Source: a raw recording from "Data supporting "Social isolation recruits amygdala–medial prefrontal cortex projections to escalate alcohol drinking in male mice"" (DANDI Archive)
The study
The authors image neurons of the basolateral amygdala or medial prefrontal cortex in male mice before or during social isolation, and ask how isolation and the amygdala-prefrontal pathway affect alcohol drinking and neural responses to alcohol and social contact.

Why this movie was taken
It is one of many resident-intruder recordings, made with and without optogenetic stimulation, before and after 14 days of isolation. Here mouse M2-2 (C57BL/6J) is freely moving in its home cage before isolation, on a day without stimulation. An unfamiliar juvenile was added roughly 60 s before the clip and is present throughout; contact times are not stored. Prelimbic cortex expressing GCaMP7f (brighter when a neuron is active) is imaged by one-photon miniscope through a GRIN lens. Amygdala neurons were given Chrimson, not driven here. Left: background-filtered fluorescence. Right: each pixel minus its 25th percentile in this clip (a difference, not dF/F). The excerpt lasts 59.7 s, 200 frames about 0.3 s apart, each averaging three raw frames. Contrast is fixed; motion and bleaching are uncorrected; the view may be rotated or mirrored. Scale not recorded; behaviour not shown.

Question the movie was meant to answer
How does activity of prelimbic neurons vary over time while a juvenile is present, before isolation and without stimulation?

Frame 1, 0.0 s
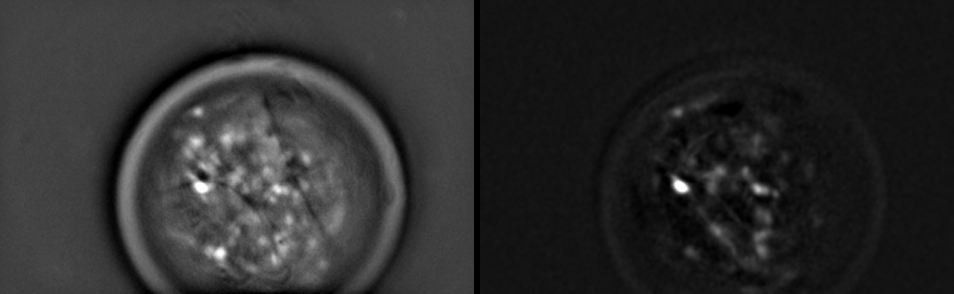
Prelimbic neurons, a medial prefrontal population, are being filmed through the GRIN lens while their owner shares its home cage with an unfamiliar juvenile. When one of these cells fires, calcium enters through voltage-gated channels and binds GCaMP7f, so a burst of spikes appears as a quick brightening that fades over a second or so as calcium is pumped out. Blood vessels cross the tissue as dark branching lines because haemoglobin absorbs the light. From other work, prelimbic cells receive amygdala, thalamic and hippocampal input, and small, differing subsets respond during social approach and contact. Here the Chrimson-bearing amygdala inputs are not driven, so the clip probes ordinary pre-isolation activity.

The network is already sparsely active at the start. One neuron beside a vessel stands far above its own low level, a few cells near the centre and below it are moderately raised, and most others sit near baseline although their somata are visible in the filtered view. That strong cell has probably just fired a burst. The thin streaks along vessels in the difference view more likely reflect brain movement than neurites firing, and diffuse glow may include out-of-focus cells and neuropil. Without contact times, none of this can yet be tied to the juvenile.

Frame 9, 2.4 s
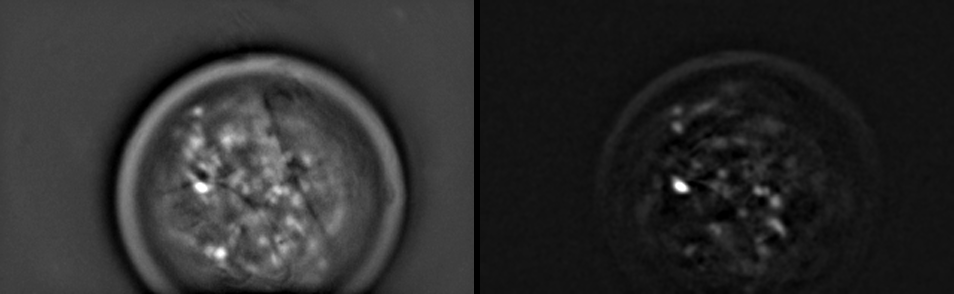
The active subset of prelimbic neurons is turning over as its strongest member begins to fade. The neuron beside the vessel peaks within the first 0.6 s and then dims steadily: the unsaturated flanks of its soma lose roughly a quarter of their signal by 2.4 s, although the core still looks full. That fits a burst that has just ended, or spiking that is already tapering, with calcium being pumped out.

The raised cell near the centre also dims gradually. Between 1.5 and 2.1 s, a compact soma near the lens edge rises from background and stays raised, and another below the central cell brightens through 2.4 s; both have probably begun new bursts. An elongated soma lower down does the same, rising from background in well under a second to a peak at 2.4 s. The lens rim and vessel edges change too, but the tissue moves far too little to create this rise, so it is probably another recruit. Such staggered onsets suggest that different inputs or local inhibition select different cells, rather than one network-wide volley.

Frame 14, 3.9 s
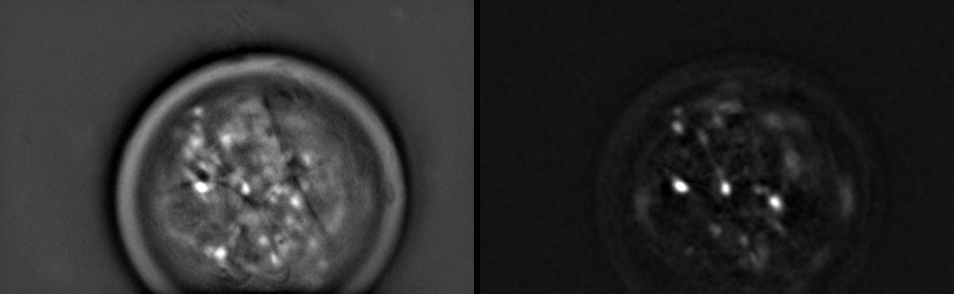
Two more prelimbic neurons join the vessel-side cell in strong activity, each on its own schedule. The cell off-centre, beside a dimmer pair, was already raised; its GCaMP7f signal climbs to about 3.6 s, then levels off. The central neuron starts rising near 2.7 s and is still climbing at 3.9 s. A rise lasting about a second suggests a sustained spike train, with calcium entering faster than it is cleared, rather than one brief burst.

A thin straight line running from the central soma brightens along with it. This is probably its dendrite, loaded with calcium as spikes invade it, so this line, unlike the earlier streaks, fits a neurite better than movement.

The elongated lower patch fades and the adjacent pair dims slightly, so activity is concentrating in a few cells rather than rising everywhere. Shared input or chance could explain the overlap. Broad patches near the lens margin also strengthen, but may reflect defocused cells, neuropil or a small focus shift.

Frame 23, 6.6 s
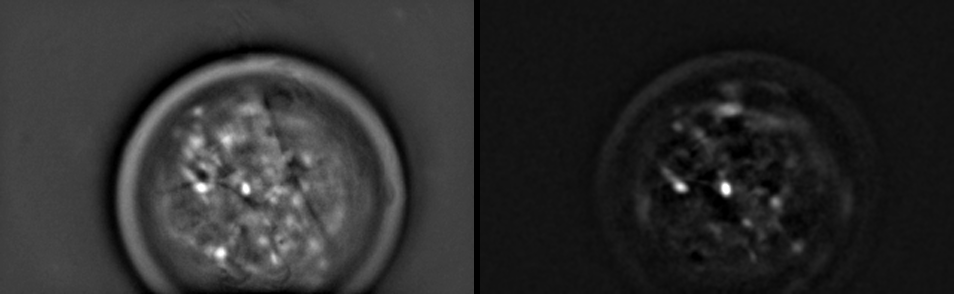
The three strongly active prelimbic neurons now part ways. The central cell climbs to a peak at about 5.2 s and then turns down behind its saturated core, losing about a tenth by 6.6 s, so its firing has probably begun to ease. The cell beside the dimmer pair drops most between 4.2 and 4.8 s and then declines more slowly, as expected when firing largely stops and calcium is pumped out and unbinds from GCaMP7f. The vessel-side soma continues its steady decline, to about half its opening signal by 6.6 s. Their peaks fall at different times, which argues against one shared drive setting all three cells' activity.

The central cell's presumed dendrite rises with the soma but fades first, from about 5.7 s, to roughly 60% of its peak by 6.6 s. Thin processes clear calcium faster than somata, so this order fits a dendrite, although background texture changes at the same time. The streak beside the vessel-side cell keeps growing while that soma falls, so it is probably a separate neighbour or process rather than this cell's own dendrite.

Two small somata toward the lower lens edge rise weakly by 6.6 s, possibly new recruits.

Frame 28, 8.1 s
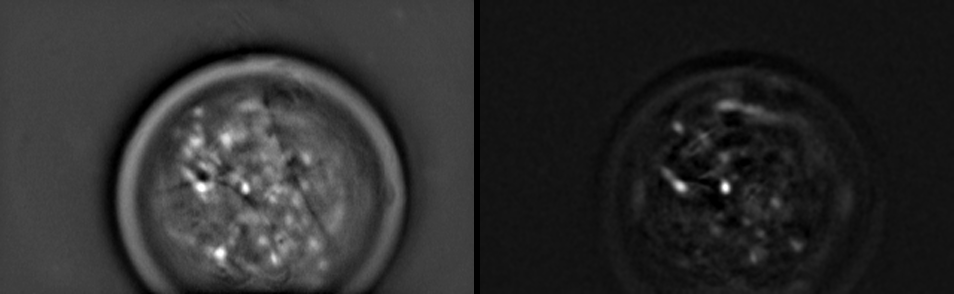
The active set of prelimbic neurons is easing without any strong new recruit. The central cell remains brightest, but its saturated core shrinks from about 6.9 s to 8.1 s, so its calcium is falling as firing slows and pumps catch up. The vessel-side soma changes little, perhaps through some continued firing, while the cell on the central neuron's far side dims. A small soma nearer the lens edge, one that was already active at 2-4 s, rises slightly by 7.5 s and stays up, a possible weak second burst. These differing courses again fit cell-specific drive.

Fine crossed lines sharpen at 7.8-8.1 s among the upper cells, together with thin lines near the dark vessel leading to the central soma and a darker lens rim. Their joint appearance points to a small brain or focus shift rather than several neurites firing. They run at other angles than the central cell's presumed dendrite, which rose and dimmed with its soma and not with the shifts, so the dendrite reading still stands.

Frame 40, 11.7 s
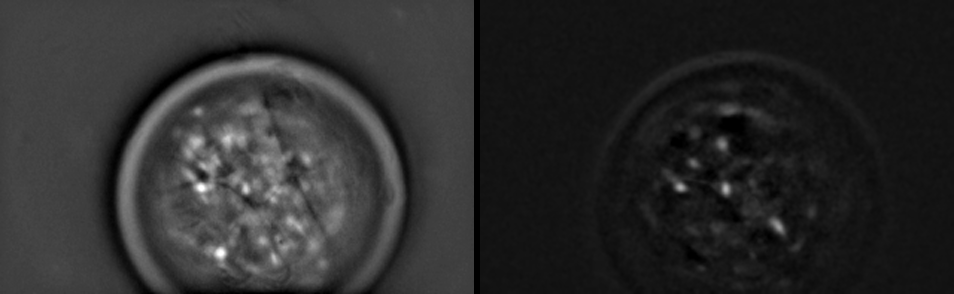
Activity is passing from the earlier prelimbic neurons to several new ones while the old ones wind down. The central cell dims steadily from 8.7 s, and the vessel-side soma is clearly weaker by 11.7 s. The central cell took about 5 s to halve from its peak, twice as long as the cell beside the dimmer pair, which suggests that its spiking tapers rather than stops; a larger calcium load or more indicator could also slow it. The small soma near the upper lens edge fades by about 10 s.

Meanwhile, a compact soma above the vessel-side cell rises by 9.3 s, peaks near 10.8 s and is already fading at 11.7 s, while one above the central cell follows at 9.9-10.5 s and stays raised. The changeover fits shifting inputs or local inhibition, though chance timing could produce it too.

The elongated soma near the lower vessel that was active at 2.4 s brightens again, from about 11.4 s, and is strong by 11.7 s. The lens rim brightens and dark patches deepen together with it, but the tissue moves too little to account for this rise, so the cell has probably fired a second burst.

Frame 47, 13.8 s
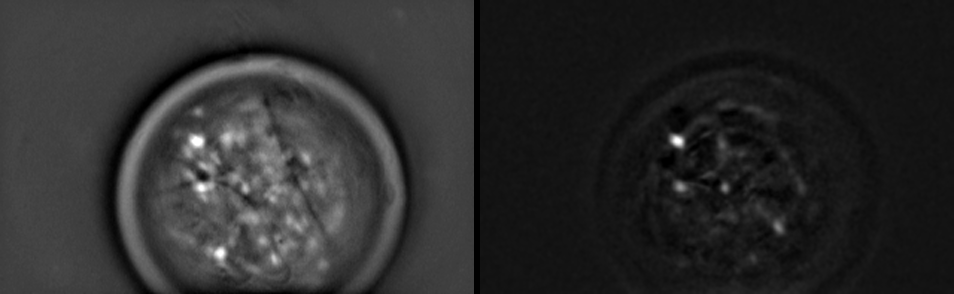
A new prelimbic neuron switches on strongly near the upper lens edge while the earlier activity continues to wane. Its compact soma leaves its quiet level at about 12.9 s, stands out by 13.2 s and reaches display saturation by 13.8 s. The lens rim changes at the same time, but the tissue shift can account for less than a tenth of this rise. The neighbours do not brighten similarly, which fits calcium building up during a spike train and input selective for that cell.

The central cell dims further, whereas the vessel-side soma holds nearly steady, probably through continued modest firing. The elongated lower soma peaks around 12.0-12.3 s and then fades smoothly while outlasting the rim change, as calcium would after a burst.

The soma above the vessel-side cell fades smoothly from its peak near 10.8 s, before the shift, so its burst has simply ended. The one above the central cell holds until about 12.3 s and then weakens more slowly, its outline smeared by arcs at 13.5-13.8 s. The handover to that pair was therefore real but brief.

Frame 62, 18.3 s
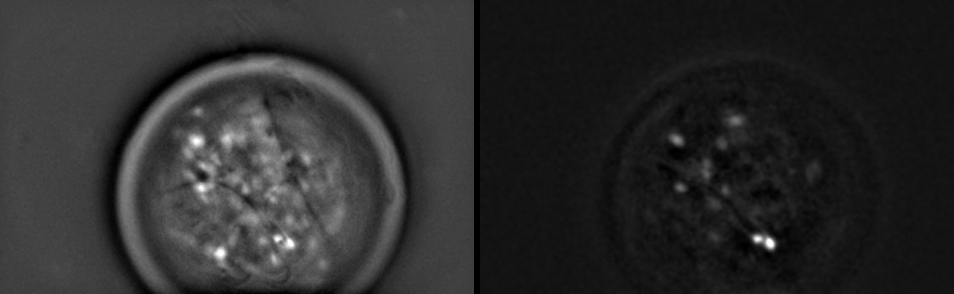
Activity moves to two neighbouring prelimbic neurons beyond the lower end of the oblique vessel, while the upper lens-edge cell winds down. One of the neighbours brightens by 15.3 s and dips by 16.2 s as the other appears; both then climb to near saturation by 17.4-18.3 s. Their different starts suggest two cells with partly separate input, although the later joint rise could reflect shared drive or overlapping blur. Such a ramp fits calcium building up during repeated spiking.

The upper soma fades gradually after 14.4 s, outlasting the motion-like arcs, which strengthens the case for real firing; its slow decline suggests spiking that tapers off. The elongated patch also fades smoothly, as a calcium signal would.

The soma above the central cell looks compact again once the arcs subside, so it was probably a real active cell smeared by movement. By 18.3 s another upper cell brightens, and a weak pair may be joining, but a darkening vessel line means a small shift could contribute.

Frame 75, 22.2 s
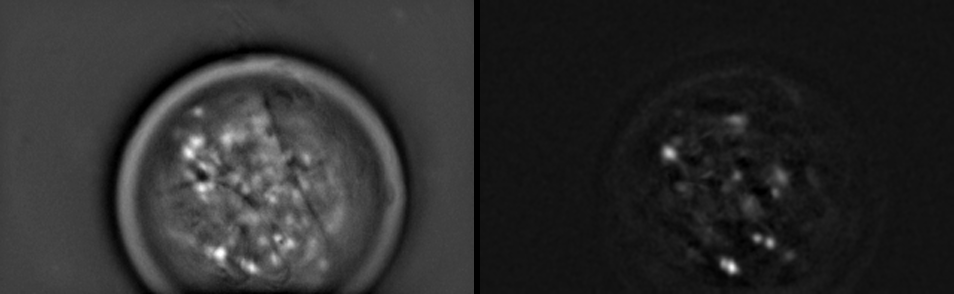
Prelimbic activity spreads from the neighbouring pair to several separated neurons, with staggered starts. The pair dims together from about 18.9 s and is still visible at 22.2 s. That slow fall suggests spiking that tapers rather than stops abruptly. Its parallel course fits shared drive a little better than before, though overlapping blur remains possible.

Near the lower lens edge, a soma emerges weakly at 18.9 s and reaches saturation by about 21 s, as calcium builds up over repeated spikes. Its elongated outline may hide a second cell. Another neuron toward the upper lens edge is faint at 20.4 s but strong by 21.0-21.6 s, while its previously active neighbour fades. Both are visible at once, so this is a new cell rather than a shifted one.

Across the oblique vessel, a small soma peaks near 20.4 s and then dims as a blurred patch brightens beside it, probably a defocused neuron. Vessel lines also shift, so the weaker central glow is uncertain.

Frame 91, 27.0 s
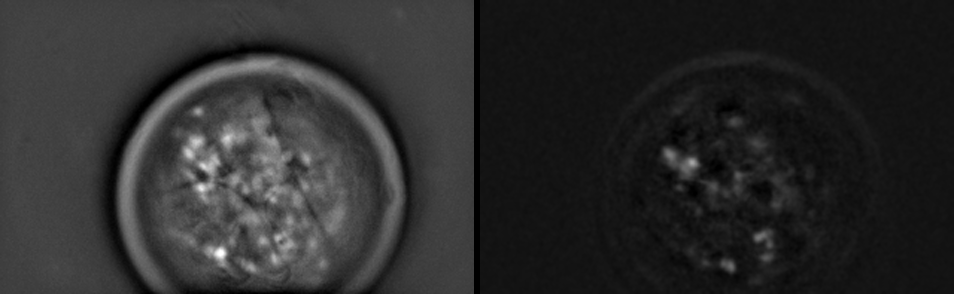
Prelimbic activity changes hands among near neighbours: cells active at 22.2 s wind down while cells close to two of them switch on. The neuron toward the upper lens edge dims gradually. Beside it, toward the lens centre, a diffuse glow at 23.7 s becomes a distinct soma by 24.6 s, and by 27.0 s it outshines its neighbour. It lies where the soma above the vessel-side cell was active near 10.8 s, so the same cell is probably firing again. A ramp over about 3 s fits calcium building up during repeated spiking.

The lower-edge signal falls steadily and keeps two lobes, strengthening the case for two cells there. The pair near the oblique vessel also fades until 24.6 s; then signal appears beside it at 25.5 s and below it by 26.1 s, both persisting, probably from newly active neighbours. Nothing here shows that one cell drives the next; with many cells active in turn, chance could bring neighbours together.

Between these groups, a cell-like patch appears at 25.5 s along with arcs and a changed lens rim, then weakens, so movement may contribute. The defocused patches fade too.

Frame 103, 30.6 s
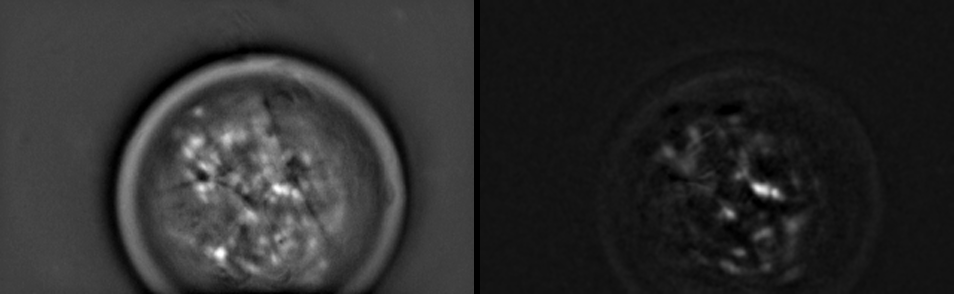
Prelimbic activity shifts from the upper lens-edge pair to a stepwise series of neurons nearer the lens centre and oblique vessel. The upper pair fades slowly, as expected when spiking tapers. A central cluster brightens by 28.2 s, shows three separate small spots, probably different cells, around 28.8-29.1 s and then weakens. Beside it, toward the oblique vessel, a compact soma emerges from diffuse glow at 28.8 s and peaks near 29.7 s. An adjacent elongated signal starts at 29.4 s, climbs steadily and outshines it by 30.6 s, while the first already dims and both remain separable. This is probably a second neuron building up calcium through repeated spikes. Another soma below the centre follows at 30.0-30.6 s.

Nearby cells again start separately, which fits partly separate inputs or simple chance; direct excitation from one to the next cannot be inferred.

At 30.6 s, arcs and deepened dark patches reveal movement, which smears the upper cells. The elongated cell's rise shows no jump at that moment, so its brightening reflects real firing.

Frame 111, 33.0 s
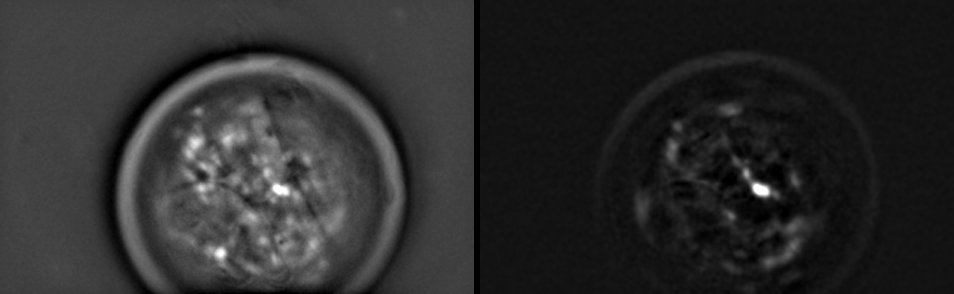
One prelimbic neuron near the oblique vessel comes to dominate as its neighbours wind down. The larger lobe of the bright pair saturates and broadens by about 31.8 s, then stays bright, so its spike train has probably continued. The smaller lobe, past its peak since 29.7 s, keeps dimming. Their opposite courses strengthen the case for two cells and argue against sustained common drive.

A thin line runs on from the dominant soma by 31.5 s and persists through 33.0 s. It parallels the central cell's presumed dendrite and does not follow the tissue shifts, so it fits a calcium-loaded dendrite. Its owner is less certain, because a small spot on the line brightens at the same time, peaking near 32 s, and could be a soma with its own process. The bead nearer the dominant cell, brighter by 32.7 s, lies at a spot that was active in the central cluster at 28.5 s, before this neuron fired. That favours another small soma over a dendritic segment.

The central cluster otherwise fades by 31.5 s; the soma below it holds until about 32.1 s, then dims, consistent with spiking that tapers. The 33.0 s changes near the lens margin accompany a brighter rim and dark streaks, so movement probably contributes.

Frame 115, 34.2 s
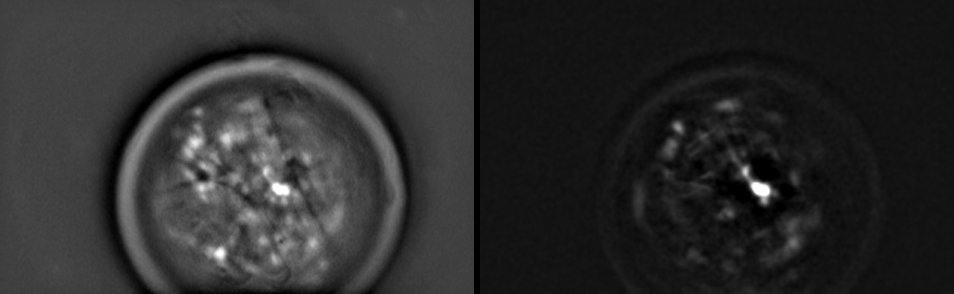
The dominant prelimbic neuron beside the oblique vessel is still strongly active, and its calcium is still rising. Its soma remains saturated, but its flanks brighten again between 33.3 and 34.2 s and the dark surround deepens, as background filtering would produce around a brightening source.

The bead beside it brightens until about 33.9 s while the line beyond it has already begun to weaken. A dendritic segment should follow the line it belongs to, so this separation strengthens the reading of the bead as a small separate soma, with the line as an underlying process. A short extension emerges on the dominant soma's lower side by 33.6 s and strengthens, perhaps a dendrite or an overlapping cell.

Near the upper lens edge, one small soma, at the site active in the first seconds, brightens through 33.6-33.9 s while its neighbour stays similar, so a further burst is likely. The patches along the lens margin mostly weaken, and may be defocused cells or a product of movement. The crossed lines at 34.2 s probably reflect tissue shift.

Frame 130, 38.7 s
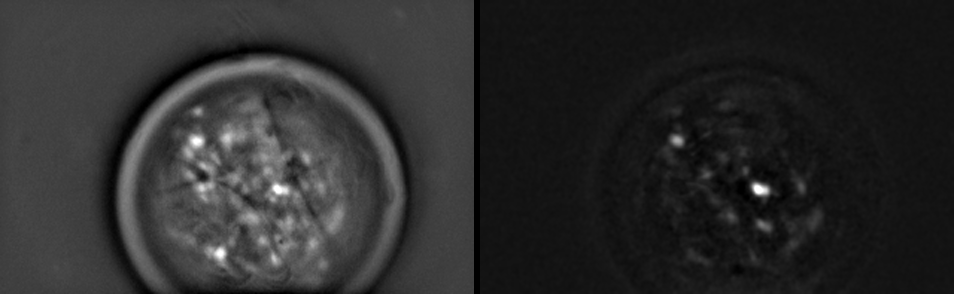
The dominant prelimbic neuron beside the oblique vessel is past its peak, with its calcium falling slowly. Its signal tops out at about 34.5-34.8 s, begins to fall behind the saturated core, and is near half by 38.7 s, while the dark surround retreats, as expected if that halo came from filtering around a bright source. A fall this slow suggests that spiking is tapering rather than stopping. The thin line is nearly lost by 35.7 s and the lower extension fades ahead of the soma, as thin processes clearing calcium faster would. The bead fades on its own course, halving in about 2 s, as a separate small soma would. Arcs around 34.8-36.6 s show that tissue shift also contributes.

Near the upper lens edge, the small soma that had brightened fades by 35.7 s. Its compact neighbour stands out abruptly at 34.8 s and remains bright. It is the same cell that fired strongly at 13-18 s, so that neuron is probably firing again, though movement may sharpen its onset.

Below the dominant cell, another soma appears weakly at 35.7 s, fluctuates, and is clearer by 38.7 s, possibly through renewed bursts. The lower marginal patches fade, so activity remains sparse.

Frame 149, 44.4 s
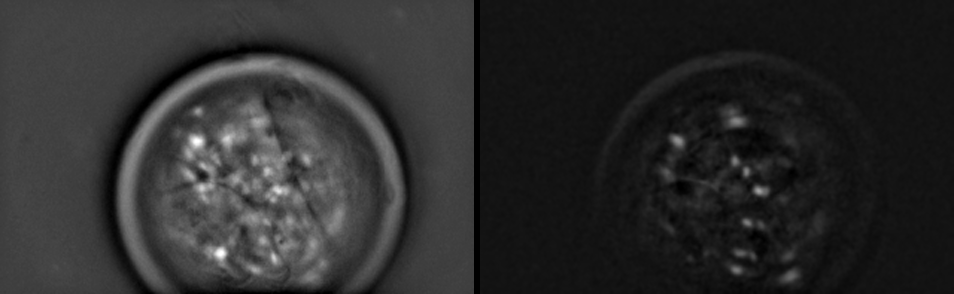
Prelimbic activity is spreading from the waning dominant neuron to several modestly active cells. Its neighbour toward the upper lens edge, the bead of 33-35 s, is barely visible at 38.7 s, strong by 39.6 s and at its peak around 40.5 s, then fades over about 4 s. The dominant soma dims throughout, which settles the bead as a separate cell, firing a compact spike train that then tapers. A third soma in line with them appears by 43.5 s, peaks near 43.8 s with a thin process trailing from it, and is already dimming at 44.4 s.

The soma below the dominant cell fades after 39.6 s, and a neighbour appears beside it at 44.1-44.4 s. Nearer the lower lens edge, a soma emerges weakly at 41.4 s and strengthens through 43.8 s beside a thin signal already present, possibly a process or vessel edge.

Rim and vessel-line changes at 42.6 and 44.4 s reveal movement. The third soma and lower cell are nevertheless clear at 43.5 s, when the rim change subsides, supporting real firing. So is the upper patch that was active near 19 s, which climbs steadily from 43.2 s through 44.4 s and is probably firing again.

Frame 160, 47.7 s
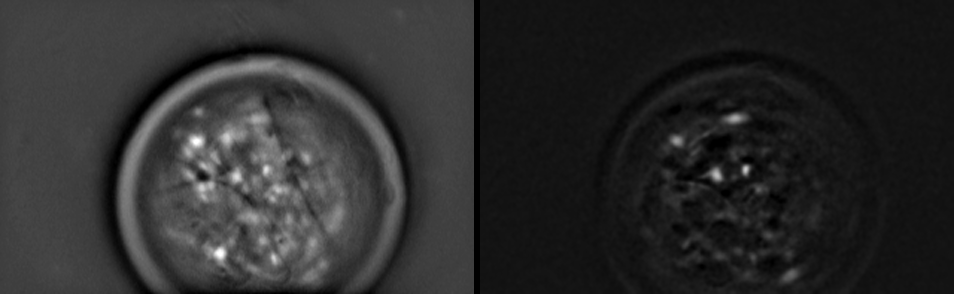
Prelimbic activity condenses onto two nearby central neurons as most of the cells active at 44.4 s wind down. Of the three somata in line beside the oblique vessel, the middle one dips at 45.0 s, then climbs to a peak near 46.5 s, its second burst in about 6 s, while the outer two, including the formerly dominant cell, fade. A new soma nearer the centre emerges at 45.0 s, strengthens to a peak near 47.1 s and stays bright. Their overlapping ramps fit repeated spiking and perhaps related input, but the outer cells' decline argues against one drive shared by the whole group.

Both remain strong at 47.1 s, when the rim signal nearly vanishes, so movement alone cannot explain them. The upper patch peaks near 45.9 s and also survives then; its lower lobe outlasts the upper, suggesting two cells. The lower somata mostly weaken.

At 47.7 s, arcs and dark patches signal another tissue shift, leaving the upper-left soma's rebound and the new cell's pointed extension uncertain.

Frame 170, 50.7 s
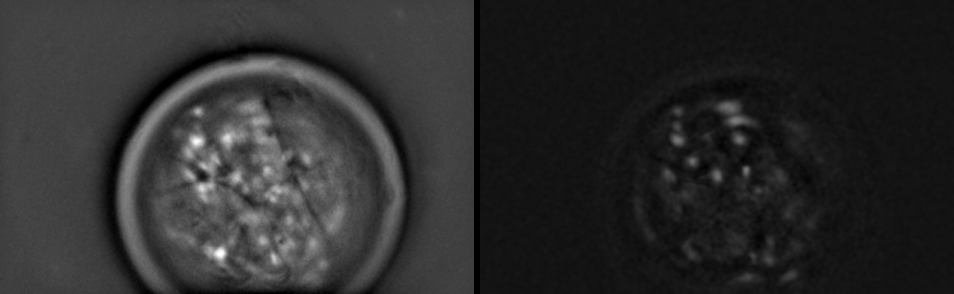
Prelimbic activity is spreading again from the two central neurons into several modestly active cells, mostly toward the upper lens edge. The central pair dims gradually through 50.7 s, as expected when spiking tapers and calcium is cleared. Meanwhile a soma below the elongated upper patch emerges faintly at 48.6 s, is distinct by 49.8 s and then stays up, fitting a short spike train. The patch's upper lobe strengthens over the same period as its lower lobe weakens, further supporting two cells.

The upper-left soma whose rebound was uncertain stays bright after the arcs subside, so it was probably really firing. As it slowly dims, one neighbour appears above it by 49.8 s, then a second is clear at 50.7 s, when a separate soma also appears nearer the centre. These staggered starts again suggest local recruitment through partly separate inputs, though chance could suffice.

The pointed extension of the central cell disappears at 48.3 s and returns faintly as its soma fades, favouring a vessel edge or tissue shift over a dendrite.

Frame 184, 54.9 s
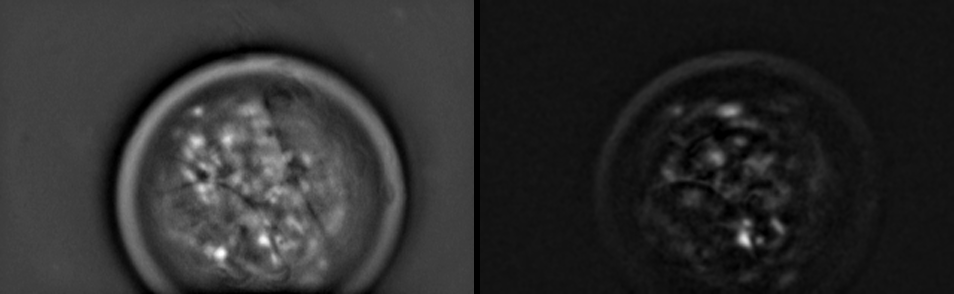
Prelimbic activity moves from the upper cells to neurons beside the lower oblique vessel, through bursts of different lengths. A compact soma below the centre is bright at 52.2 s, much dimmer by 52.8 s and almost gone by 53.4 s. This is the fast fade expected after a brief burst. The elongated soma nearer the vessel, already active at 2.4 and 12 s, fires again: it appears by 52.2-52.8 s, peaks around 53.4 s and halves in about 2 s. Its two earlier bursts faded at much the same rate, so this is probably how quickly this cell clears calcium once firing stops. Another soma starts faintly at 53.4 s and is strongest at 54.9 s, still climbing, with a small neighbour joining it. This order may reflect staggered recruitment, though chance remains possible.

The soma below the upper patch peaks near 52.2 s, then fades with most upper cells, while a blurred soma between them and the centre appears by 54.3 s. A diffuse patch across the vessel swells and wanes, probably defocused cells or neuropil.

At 54.9 s a brighter rim and sharp dark vessel lines reveal tissue shift, so the new central texture and smallest lower spot are uncertain.

